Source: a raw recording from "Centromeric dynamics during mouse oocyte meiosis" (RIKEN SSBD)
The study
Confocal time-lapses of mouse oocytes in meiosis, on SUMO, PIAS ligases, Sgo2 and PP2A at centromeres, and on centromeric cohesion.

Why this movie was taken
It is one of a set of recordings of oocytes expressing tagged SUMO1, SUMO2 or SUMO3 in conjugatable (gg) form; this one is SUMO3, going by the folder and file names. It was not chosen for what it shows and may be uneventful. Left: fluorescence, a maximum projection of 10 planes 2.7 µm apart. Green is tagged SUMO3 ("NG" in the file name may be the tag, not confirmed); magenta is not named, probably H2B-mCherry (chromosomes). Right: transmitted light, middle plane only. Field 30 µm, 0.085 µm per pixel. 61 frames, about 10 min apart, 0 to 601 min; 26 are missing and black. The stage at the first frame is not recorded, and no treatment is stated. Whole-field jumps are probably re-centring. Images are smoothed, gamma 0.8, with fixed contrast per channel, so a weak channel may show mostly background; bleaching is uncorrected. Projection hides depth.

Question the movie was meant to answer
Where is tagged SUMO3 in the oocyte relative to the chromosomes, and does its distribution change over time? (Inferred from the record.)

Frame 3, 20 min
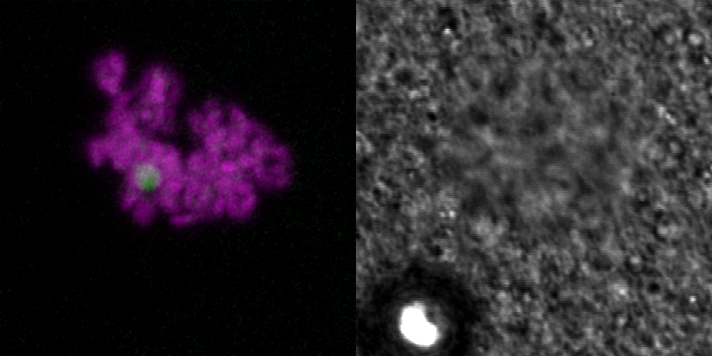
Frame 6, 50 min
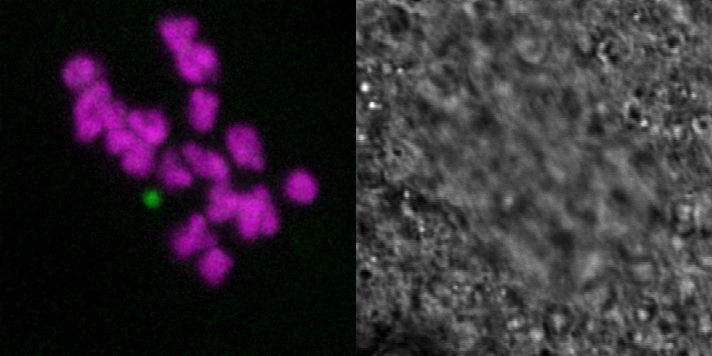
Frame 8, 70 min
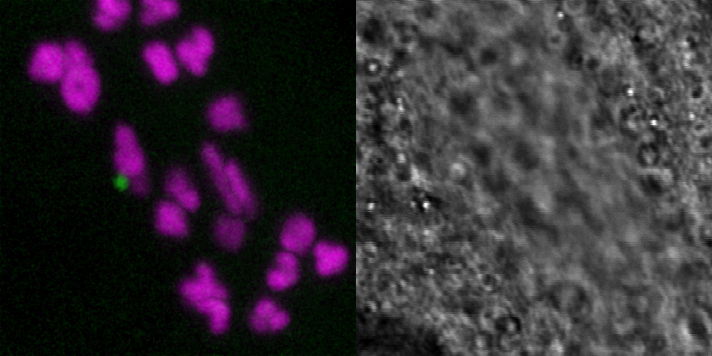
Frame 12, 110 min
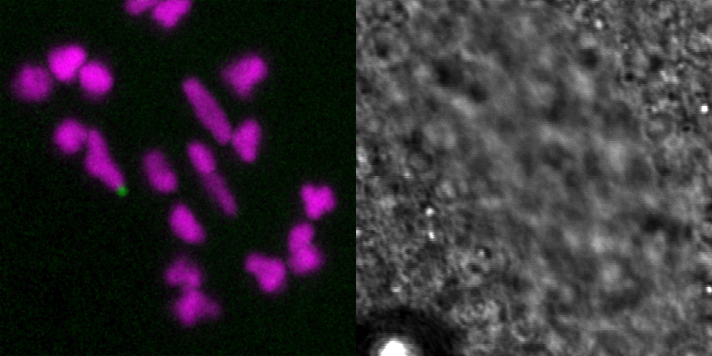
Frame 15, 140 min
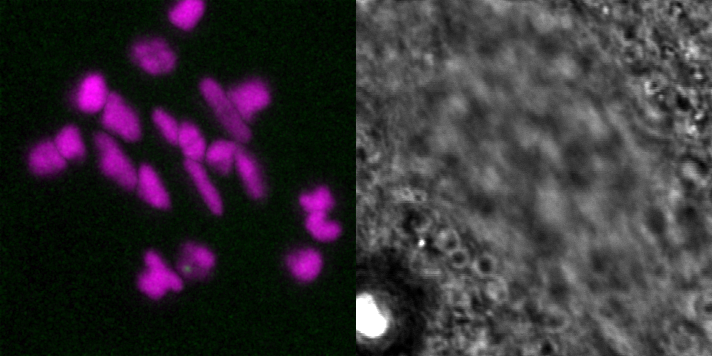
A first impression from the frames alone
SUMO3 leaves the bivalents in prometaphase I and returns well before anaphase I. Seen: the chromosome coat at 20 to 50 min falls to near background by 110 min, is lowest at about 280 to 341 min, then rises from about 381 min and doubles between 421 and 471 min, with homologues still together. H2B does not follow this course, and bleaching cannot produce the rise. Inference: chromosomal SUMO3 falls and rises roughly inversely to the expected Cdk1 activity (known: high through prometaphase and metaphase, falling as cyclin B is degraded before polar body extrusion). The return could therefore be an early sign of the exit from meiosis I, through changing SENP or PIAS activity. Plainer alternatives are renewed supply of tagged SUMO3 from injected mRNA, or passive equilibration.

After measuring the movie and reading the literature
SUMO3 returns to egg chromosomes before they separate
In two of four filmed mouse eggs, a tagged SUMO3 protein that had left the chromosomes built up on them again, partly as small dots, about 50 to 100 minutes before the paired chromosomes were pulled apart; why it returns was not tested.

The proposed cause is untested. These movies carry no Cdk1 readout, conjugation-dead SUMO3, APC/C block or centromere marker, and one oocyte (L23) speaks against a simple exit signal. What follows concerns the observation.

After nuclear breakdown, tagged SUMO3 coats the condensing bivalents and then leaves them: in this movie the chromosome-to-cytoplasm ratio drops from 4.7 at 40 min to 1.14 at 110 min, then stays at 1.1-1.3 until 360 min. The reported minimum at 280-341 min mostly reflects a cytoplasmic fall.

From about 390 min signal returns. The excess over cytoplasm grows from 0.6 units at 360 min to 3.5 at 470 min, homologues still paired; by 510 min they are apart. From 420 min chromosomes exceed every shifted-mask placement. H2B rises only 15-20%, and bleaching acts the other way. Cytoplasmic SUMO3 rises too, but the plateau spans the same cytoplasm levels, and late frames exceed its prediction by 3 baseline SD at 410 min and 14 at 470. These describe one oocyte and are not p values. Dots rise from 0-0.4 to 1.4 per 1000 px, beside a fainter coat; calling them centromeric is inference.

The count is two of four SUMO3 oocytes. L20 repeats it: ratio 0.98 at 330 min to 1.65 at 500 min, still joined, clear of shifted masks from 450 min. Against it, L20 began at about 1.3 and its supply line is extrapolated. L23 brightens for hours without dividing by 630 min. L25 is too dim and lacks key frames. SUMO2 (one movie) stays near 1.1 until separation, and SUMO1 (one movie) never enriches, too few to claim selectivity.

Could the processing make it? Maximum projection hides depth, and approaching the cortex lowers cytoplasm beside the spindle, inflating ratios. Exceeding the brightest cytoplasmic placements, the dots and the negative SUMO1 and SUMO2 movies argue against this, but no distance-to-cortex correction or single-plane check was made. Gamma was undone; contrast is fixed; missing frames blur the lead to 50-100 min.

I keep recruitment in these two oocytes at about 80%, and a Cdk1 or APC/C report at 20%; slow metaphase loading is likelier.

Nearest opened paper: PMC11496499 shows endogenous SUMO2/3 on chromosomes at pre-MI, MI and anaphase I in fixed oocytes, without loss or return. A review places SUMO2/3 at centromeres at MI. The source paper was unavailable; file names tie this movie to its Figures 1E and S1D-E, so the time course is probably there. What may be new is only the onset before separation in two oocytes.

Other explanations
1. Passive supply or recovery of tagged SUMO3. For: cytoplasm rises too, main 3.2 to 5.4, L20 about 2 to 5.5. Against: in main, cytoplasm of 6-9 units at 110-220 min gave a ratio of only 1.1, and late residuals reach 14 baseline SD. In L20 this is only extrapolation. About 10% as whole cause; probably contributes.
2. Slow loading during metaphase, independent of anaphase. For: L23 climbs for hours with bivalents paired at 630 min. Against: L23 never lost its coat fully and may be abnormal or just late; until 380 min its ratio rises because the cytoplasm falls (chromosome signal itself falls 12.4 to about 8), and only later does the chromosome signal rise, to 26.9. About 40%; not separable from the exit model.
3. Exit signal from falling Cdk1 activity. For: 50-100 min lead in two oocytes. Against: L23; SUMO2 L10 flat at 1.10 at 370-380 min, separated at 400 min; in established knowledge Cdk1 activity climbs gradually through prometaphase I, so the early fall fits loosely. About 20%.
4. Projection or geometry: spindle nearing the cortex, fewer cytoplasmic planes beside it, bivalents stacking. For: the edge enters the field in main and L20, and the early plateau was deeper in the cell. Against: the brightest cytoplasmic placements are exceeded; dots appear; SUMO2 and SUMO1 spindles also reach the cortex without a pre-anaphase rise. About 7%.
5. H2B bleed-through, bleaching, display scaling. Against: H2B up 15-20% only, fixed contrast, dots not copying H2B. About 2%.

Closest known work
Nearest opened: PMC11496499. Fixed mouse oocytes; endogenous SUMO2/3 nuclear at GV, on chromatin after GVBD, on chromosomes at pre-MI, MI and anaphase I. Same: chromosomal SUMO2/3 before and during anaphase. Differs: no loss and return, no live timing; it even speaks against a full absence of endogenous SUMO2/3 at pre-MI. Left as new: the timed return of tagged SUMO3 before separation in two oocytes.
PMC8206635 (review, opened): cites Feitosa 2018 (not opened) for SUMO2/3 at centromeric regions at MI and MII. Same: centromere-like dots. Differs: no time course.
PMC9194678 (opened): SUMO gathers around chromosomes during and after meiotic resumption. Differs: no late metaphase rise.
PMC4616058 (opened): SENP3 near chromosomes after GVBD, then spindle; knockdown lowers SUMO2/3 conjugates. Candidate regulator only.
PMC6138424 (opened): C. elegans oocytes; SUMO on bivalent ring complexes, removed in anaphase. Same: dynamic SUMO on bivalents. Differs: opposite course in anaphase.
Ding et al. 2018: recalled, not available; probably closest and the source.

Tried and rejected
Rejected: a distinct minimum at 280-341 min (cytoplasm falls too). Rejected as sufficient in main: supply, H2B bleed-through and bleaching, mask placement. Corrected: 'whole bivalents' is incomplete, since dots rise too. Withdrawn: any claim of SUMO3 selectivity (one SUMO2 and one SUMO1 movie, two SUMO2 movies unopened). The first peak count gave infinite values because the peak finder altered the image; it was rerun on a copy and only a check's picture is used. L25: signal about 1 unit, ratio 1.15-1.28, inside the shifted-mask range; frames 42-47 missing, already separated at 470 min. L23: the ratio depends on the ring and its exclusion rule (5-7 in a check, about 2.2). SUMO2 L10 after separation: 1.54 at 450 min, then back to 1.0-1.1 at 490-510 min. Not run (calls exhausted): a distance-to-cortex correction.

